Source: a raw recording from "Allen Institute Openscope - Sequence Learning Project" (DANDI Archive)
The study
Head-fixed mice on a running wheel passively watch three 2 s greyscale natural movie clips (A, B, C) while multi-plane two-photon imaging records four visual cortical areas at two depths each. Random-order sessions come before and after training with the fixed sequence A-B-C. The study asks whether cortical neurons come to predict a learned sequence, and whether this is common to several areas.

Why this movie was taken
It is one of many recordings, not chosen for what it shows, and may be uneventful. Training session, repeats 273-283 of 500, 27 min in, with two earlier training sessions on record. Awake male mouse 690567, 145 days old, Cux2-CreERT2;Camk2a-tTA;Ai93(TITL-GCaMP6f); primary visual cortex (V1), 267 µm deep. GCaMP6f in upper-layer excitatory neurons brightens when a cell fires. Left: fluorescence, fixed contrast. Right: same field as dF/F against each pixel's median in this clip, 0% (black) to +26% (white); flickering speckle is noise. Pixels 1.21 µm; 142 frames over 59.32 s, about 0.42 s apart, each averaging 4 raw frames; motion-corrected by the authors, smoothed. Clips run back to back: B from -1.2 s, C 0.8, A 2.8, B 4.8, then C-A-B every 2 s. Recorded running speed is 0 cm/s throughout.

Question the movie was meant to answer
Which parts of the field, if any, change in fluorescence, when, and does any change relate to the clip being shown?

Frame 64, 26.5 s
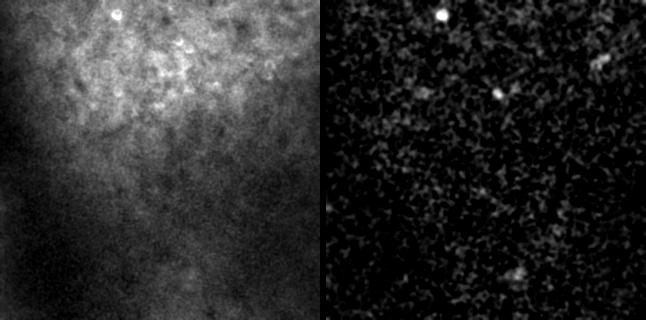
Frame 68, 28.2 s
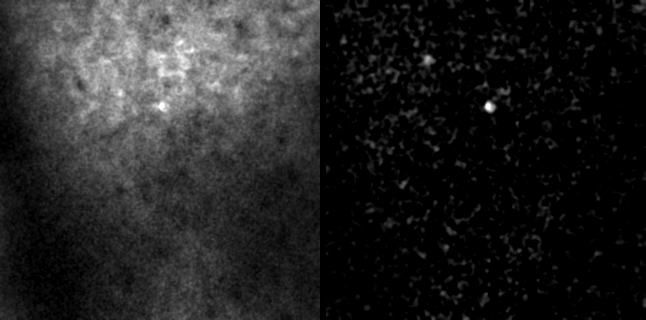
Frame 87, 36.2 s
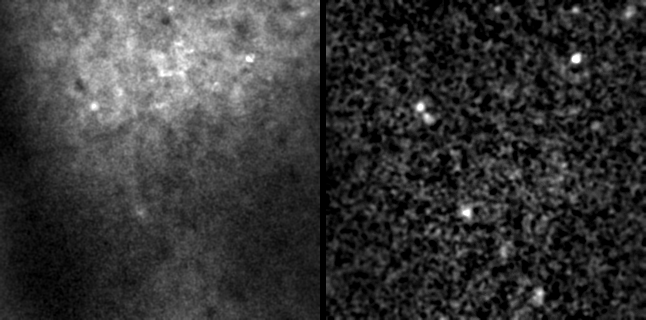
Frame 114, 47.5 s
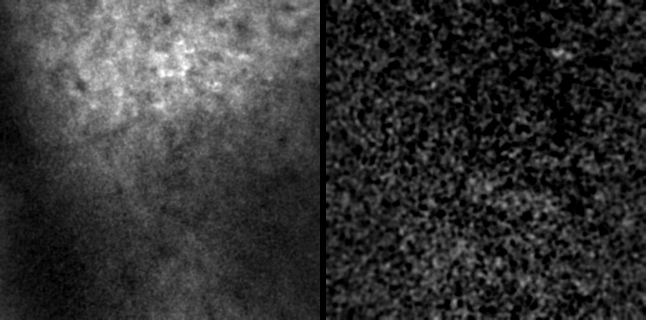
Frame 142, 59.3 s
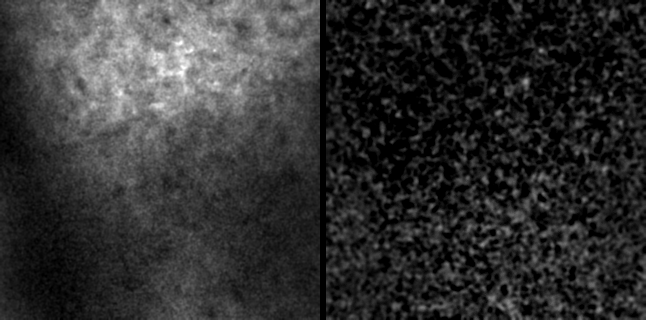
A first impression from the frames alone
The B neuron fires once per clip, late in each, for seven clips running. The notes call this a temporary loss of selectivity, but the kymograph suggests a rhythm. Events near 42.1, 44-45, 46.3, 48.0, 50.5, 52.2 and 53.9 s fall in B, C, A, B, C, A, B, one per clip and all about 1.1-1.8 s in. Their spacing is close to the 2 s clip length. Faint marks near 1.9, 10.1, 16.0 and 32.3 s also fall in the later part of C or A, so a weak late-clip drive may have existed earlier, though some coincide with wider brightening. The rhythm stops in the last C and A. Possible causes are a clip-timing or pre-transition signal, a feature shared by all three clips, an intrinsic or arousal rhythm near 2 s, or chance. Anticipation of the switch is a guess.

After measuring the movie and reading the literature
One visual neuron answers three clips mid-to-late
One mouse visual-cortex neuron answered 9 of 9 showings of its preferred clip and about half (9 to 11 of 20) of the other two clips, mostly in the second half of the clip, so its apparent seven-clip rhythm is best read as ordinary clip-driven firing that happened to succeed seven times in a row.

The strongest tests, all 500 repeats and the clip frames, could not be run, and the same cell's random-order movie agrees only in part.

The reader saw the B-preferring V1 neuron fire once per clip, mid-to-late, in seven clips. That holds in 7 of 7. Two cells touch at that spot, but after unmixing all seven events belong to the eastern one, with rises of 23-51% against about 4-5% noise. Motion and inactive regions do not explain them, and averaging four raw frames does not create such phase locking (0 of 3,000 simulations).

What changes is the meaning of the bout. Across the minute the cell answers 9 of 9 B clips and 9 to 11 of 20 A and C clips, depending on threshold, at a consistent part of the clip (p 0.001 and 0.007). Outside the bout the lock is clear in the continuous trace (p 0.0008) but weaker in event counts (p 0.015, n 7; p 0.069, n 5). The best period, 2.01 s, matches the clip. Given the hit rate, four answered A or C clips in a row is unremarkable (p 0.31-0.62). Non-B responses may have been larger then (p 0.034, uncorrected), but other cells' event counts show no surge. A one-minute excerpt can make such a run look special.

In random order four days earlier, while the mouse was still, the cell fired late in 3 of 4 B and 2 of 2 C clips but 0 of 3 A and 0 of 5 grey. C responses came earlier there and the pooled lock was not significant (p 0.28). Here A and C responses rise about 0.26 s later than B (p 0.02). Together these favour clip-driven responses over one timer shared by all clips; which feature drives them is untested. A timer specific to the trained order remains possible but unlikely. No three-clip cell outside this field was phase-locked (0 of 5).

The nearest opened paper shows V1 neurons with several brief, precisely timed, variable-gain episodes in a natural movie (PMC8397750). Another reports about ten movie-fields per V1 cell in 30 s, with tuning kept in immobile mice (PMC10619982). A V1 sequence-learning preprint reports timing signals in another design (PMC10849505). What is left as new is one cell whose episodes fall at a similar time in three clips, possibly by coincidence. No paper from this dataset was found.

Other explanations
1. Chance agreement of separate responses to A, B and C. This overlaps with the best explanation; ~35% as the reason the phases agree. Roughly 8% of multi-clip cells would have two extra fields within ~0.3 s of the B phase (inference), and E was picked from 123 distinct ROIs.
2. Time-after-onset or pre-transition signal independent of clip content: ~7%. For: same part of A, B and C in the trained order. Against: 0 of 3 A and 0 of 5 grey clips while still in random order, though those clips also end in a transition; half-rise differs by clip. Not excluded: a signal present only in the trained order.
3. Free ~2 s or arousal rhythm: ~4%. Against: clip phase held across gaps; no drift beyond resolution. Pupil not seen.
4. Real transient change of selectivity or gain late in the minute: ~25%, as an added modulation. For: amplitude p 0.034; neighbour W also has its largest events after 37 s. Against: run length unremarkable (p 0.31-0.62); A at 38.8 s fails; other cells' event counts per ABC cycle flat at 18-20 from 16.8 to 46.8 s, then 16 and 23.
5. Artefact (motion, averaging, light leak, bleed-through, splice): ~2%. Frame averaging cannot make the lock (0 of 3,000 simulations). Global brightness varies ~1% with clip phase against 23-51% events. The one-minute excerpt can make a seven-clip run look special.

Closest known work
Nearest: PMC8397750 (Xia 2021; opened, parts read). Same: mouse V1 L2/3 excitatory neurons, repeated natural movie, two-photon; a neuron usually has several short, precisely timed spiking episodes, stochastic from trial to trial, with episode-specific gain. Differs: one 30 s movie, gain compared across weeks, no sequence training. Left as new: only that one cell's episodes fall at a similar time in three different clips, which may be coincidence.
PMC10619982 (Purandare and Mehta 2023; opened, passages read). Same: V1 movie-tuned cells average 10.4 movie-fields in a 30 s movie (about one per 3 s), and tuning persists in immobile mice, so fields in several 2 s clips are unsurprising. Differs: electrophysiology, one continuous movie.
PMC10849505 (V1 sequence learning preprint; opened, passages read). Same: L2/3 V1 imaging, multi-day training, asks about stimulus timing; raised activity when an omitted element was due, and ramping before the end of grey already present at baseline. Differs: 250 ms elements with grey intervals; no single cell shown with the same late phase in three clips.
PMC8967903, PMC9020820: seen as abstracts only; behavioural-state effects on visual responses.

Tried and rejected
Could not be run: all 500 repeats, clip frames, pupil.
Rejected: neighbour contamination (all seven events stay with E); motion, repeated frames, noise events; sampling or averaging (0 of 3,000 simulations); free rhythm; bout as a special run (p 0.31-0.62); field-wide surge.
Came out against my reading: E does not answer A late in random order (0 of 6), C is earlier there, pooled lock p 0.28; outside-bout event lock p 0.069 at the strict threshold; dF/F panel lock only p 0.026-0.035.
Correction: two of the 'locked' cells that a check lists for rec_16015460 are one cell counted twice; merged, 1 of 6 is locked.

